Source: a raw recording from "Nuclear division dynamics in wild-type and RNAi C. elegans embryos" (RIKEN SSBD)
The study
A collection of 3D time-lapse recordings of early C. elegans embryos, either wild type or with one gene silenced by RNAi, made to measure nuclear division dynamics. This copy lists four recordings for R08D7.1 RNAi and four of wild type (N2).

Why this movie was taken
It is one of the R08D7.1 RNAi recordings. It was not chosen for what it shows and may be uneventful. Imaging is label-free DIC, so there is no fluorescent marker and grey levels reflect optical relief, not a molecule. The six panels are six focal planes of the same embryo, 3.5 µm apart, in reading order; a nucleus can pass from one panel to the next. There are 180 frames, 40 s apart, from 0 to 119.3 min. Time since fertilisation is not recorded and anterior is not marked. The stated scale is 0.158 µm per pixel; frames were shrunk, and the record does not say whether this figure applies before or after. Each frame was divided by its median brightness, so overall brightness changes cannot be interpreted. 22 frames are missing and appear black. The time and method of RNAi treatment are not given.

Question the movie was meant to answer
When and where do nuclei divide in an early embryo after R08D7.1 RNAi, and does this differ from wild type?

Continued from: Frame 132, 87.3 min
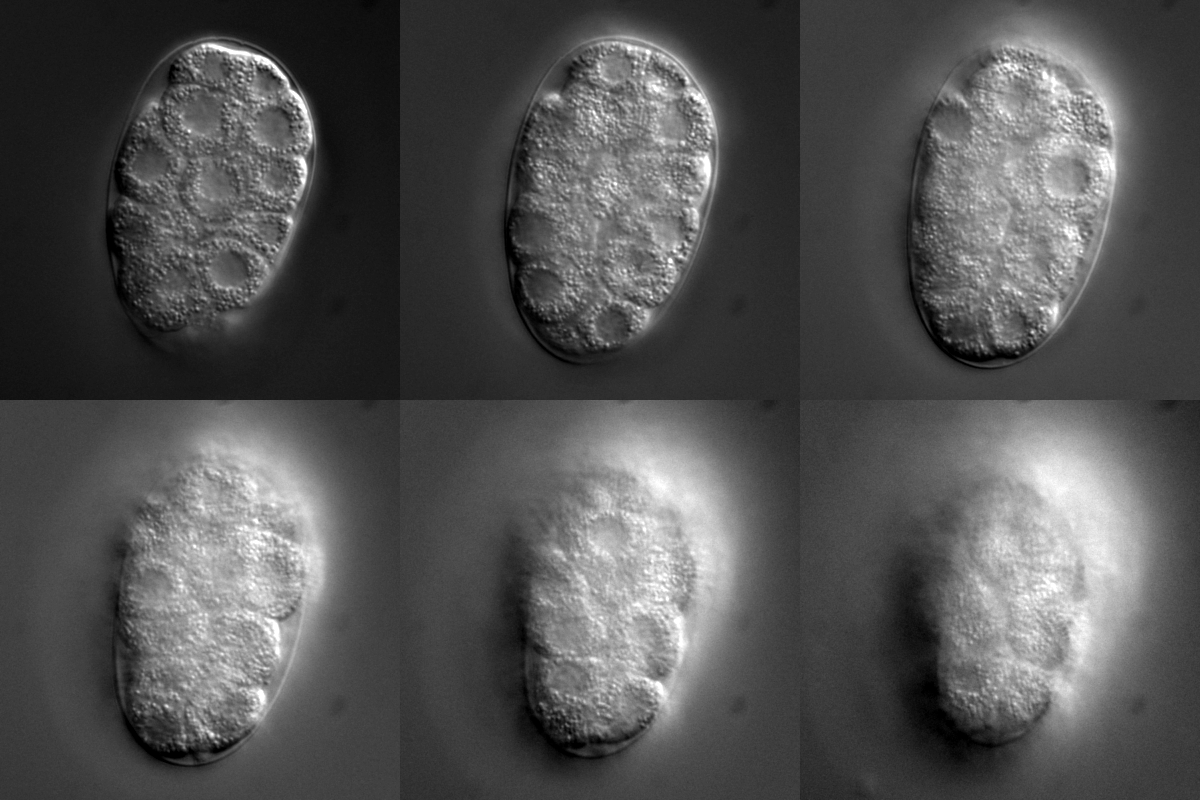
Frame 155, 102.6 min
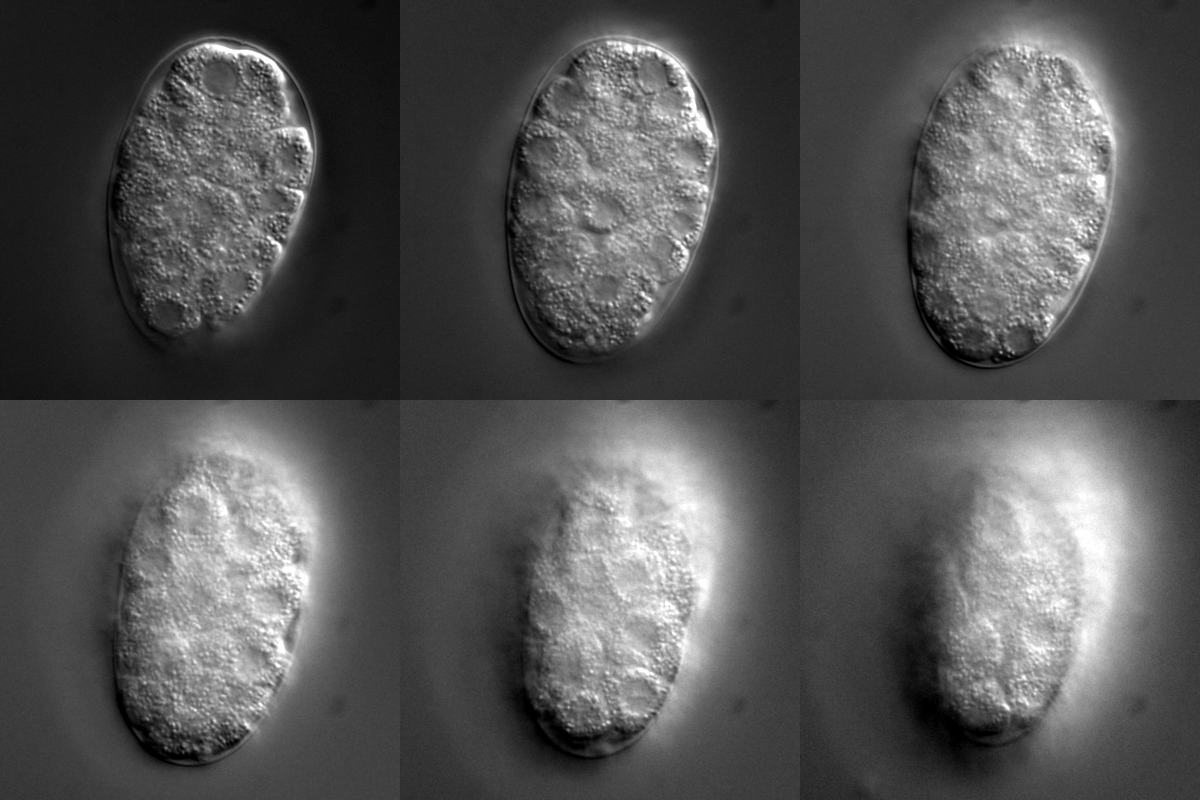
The AB descendants have gone through another mitosis, packing more, smaller cells into the same eggshell. Large nuclei across the shallow and central planes are crisp at 87.3 min, but most have faded by 92.6, so their envelopes probably broke down between. New indentations and boundaries at 94.6 and 97.3 min fit cleavage, and by 102.6 min small nuclei have re-formed. The embryo probably exceeds 40 cells if all sixteen AB cells divided. The gap since the last AB round is over 20 min, longer than before, as in wild type.

The round is less synchronous than earlier ones. Two anterior shallow nuclei stay sharp through 94.6 min before giving way to smaller ones, and nuclei at the anterior tip blur and reappear small in the same late window. These may be late AB cells or MS descendants; lineages cannot be traced. Some nuclei on the posterior ventral side also stay sharp through 94.6 min, fitting the long cycle of the E daughters.

The deep ventral gap has largely closed by 92.6 min, as expected if MS daughters finished dividing and re-adhered. Neighbours spreading over ingressing E cells could look similar, so ingression remains unproven.

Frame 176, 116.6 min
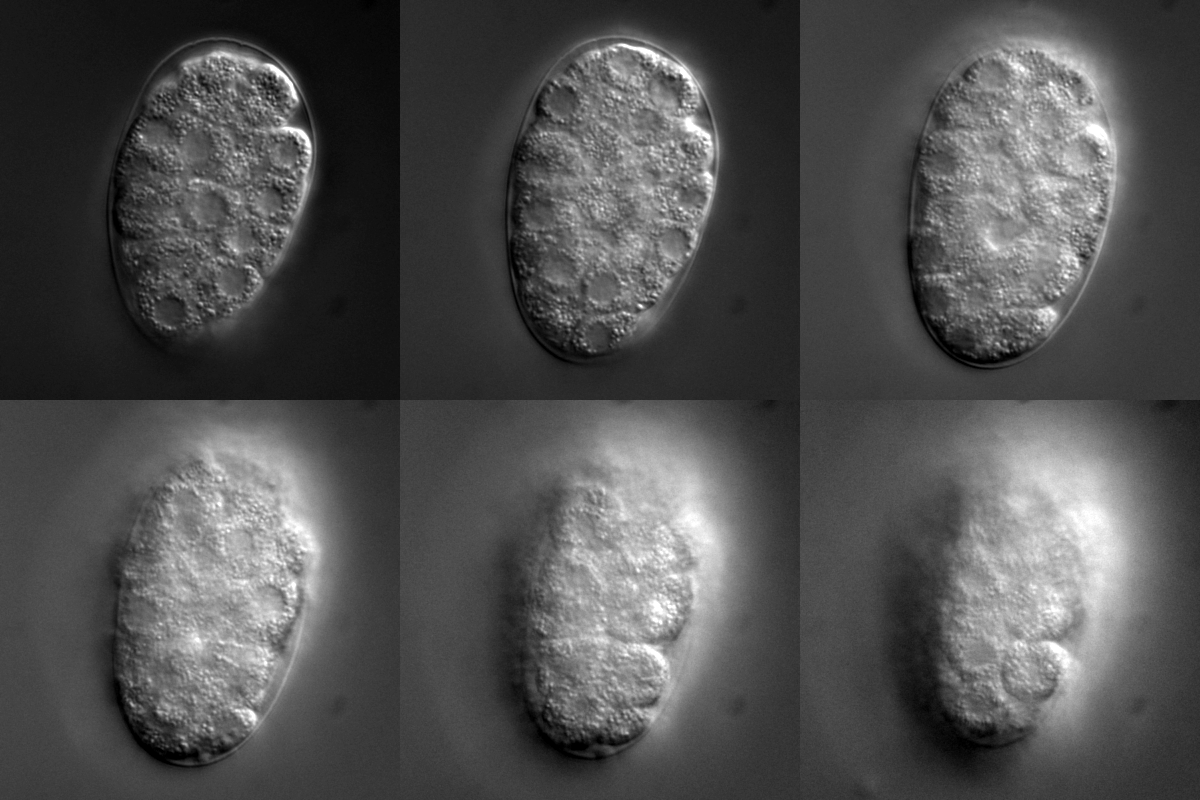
The embryo spends most of these 14 minutes in interphase, but a deep cell on the anterior ventral side then changes shape abruptly. The small nuclei re-formed by AB descendants enlarge into crisp discs, many now visible across the shallow planes, fitting nuclear import and DNA replication. No synchronous AB breakdown is evident, about 20 minutes after the last; a slowing AB clock is normal in wild type. A large, sharp nucleus in the shallowest posterior cell persists to 112.0 min, then leaves that plane as the posterior surface draws back from the eggshell; it may have divided or shifted deeper. Its position fits D or a C descendant.

Between 114.6 and 116.6 min, a deep anterior cell on the former EMS side rounds into a distinct sphere, and a cleft cuts inward beside it. Mitotic rounding or cytokinesis of an MS or AB descendant is likely, driven by cortical actomyosin; E ingression is unlikely so far forward. The paired anterior-tip nuclei stay crisp until 114.6 min, then a nucleus appears at the tip in a shallower plane, probably displaced by this movement. Lineages remain untraced.

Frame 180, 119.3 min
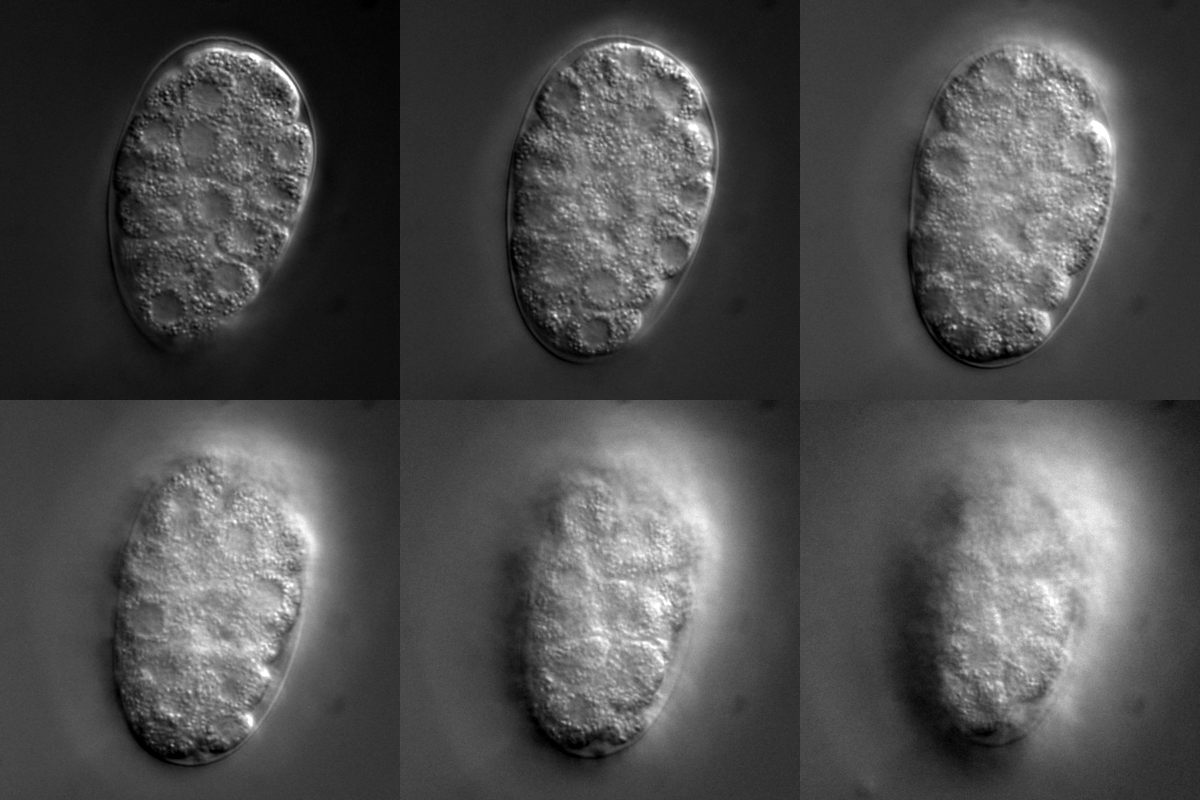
The rounding of the deep anterior cell was brief. Its sphere stands out at 116.6 min, but from 117.3 min it loses relief and by 119.3 min it has merged into a flatter deep surface, while the cleft beside it becomes shallower. Mitotic rounding followed by relaxation and re-adhesion would fit, but no daughter pair is resolved, and movement toward shallower planes is equally possible: a nucleus near the same flank becomes clear in a middle plane by 118.6 min.

At the posterior end, the cleft in the shallowest plane relaxes and a round nucleus appears there by 119.3 min. It has either re-formed after mitosis or returned from depth, so the earlier disappearance does not establish a division.

Most other nuclei stay intact, so AB cells show no synchronous mitosis before recording ends. Divisions have continued in a wild-type-like order from one cell to many, so R08D7.1 RNAi has not blocked division here, though evidence of knockdown is lacking.

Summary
This embryo divides by maternally supplied cell-cycle machinery, with PAR polarity making daughters unequal in size and timing. Pronuclei met by 1.3 min, centred and rotated by 3.3, and the zygote cleaved around 8. AB furrowed at 22.7 and P1 at 24.7, giving four cells by 28.7. ABa and ABp divided around 36–37, EMS at 41–42.7 and P2 at 44–45.3, giving eight cells.

The polar body marks the anterior end throughout. The four AB cells divided at about 53 min, with MS, E, C and P3 still in interphase. MS's nucleus broke down around 57–59 min and E's by 60.6; C probably followed near 64–65, and P3 cleaved at the posterior tip at 72–73.3, during the next AB round (70–72). A further AB round came near 91–97 min. Deep ventral rounding near 83–88 min probably marks MS daughters dividing, while presumptive E daughters kept their nuclei longer. Most nuclei were in interphase at 119.3.

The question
Partly answered. Nuclei divide in the wild-type order: AB, P1, AB daughters, EMS, P2, four AB cells, MS, E, probably C, then P3 with the next AB round. Positions also fit: P1, P2 and P3 are smaller and posterior, and EMS divides anteroposteriorly. P2 furrows about 2.7 min after EMS and P1 about 2 min after AB; one N2 embryo in the set gives about 2.7 and 2.3. I see no clear defect.

The overall pace may be slightly slow. Bursts of cell-shape change place the AB rounds from the first AB division to that of eight AB cells 49.3 min apart here, against 47.4, 44.0 and 44.7 min in three N2 recordings; a second RNAi embryo, staged less securely, took about 54.6. Temperature and knockdown are not recorded and the sample is small, so this cannot be attributed to R08D7.1. Missing frames and overlapping nuclei leave later lineages untraced.

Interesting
1. The AB clock slows: successive rounds are roughly 14.6, 16.7, 18 and 25 minutes apart. The three N2 embryos slow similarly (12.7–14.7, 14.6–15.3, 16.0–17.4, 24.0–25.3 min), so this is not an RNAi effect. It could reflect shrinking cells or a rising nucleus-to-cytoplasm ratio; the slowing is fairly sure, its cause is not. Tracing histone-labelled nuclei with and without *chk-1* depletion would test it.

2. P2 begins as a rounded oval with deep notches beside it (28.7 min), then spreads onto EMS and ABp by about 32. Falling cortical tension may let adhesion widen the contacts. The shape change is clear, the mechanism a guess. Imaging myosin and HMR-1, or weakening either, would test it.

3. A deep anterior cell on the EMS side rounds at 114.6–116.6 min, then flattens by 119.3. Its anterior position makes E ingression unlikely. Mitosis in an MS or AB descendant is possible; confidence is low. Membrane and histone markers with finer focal steps would identify it.

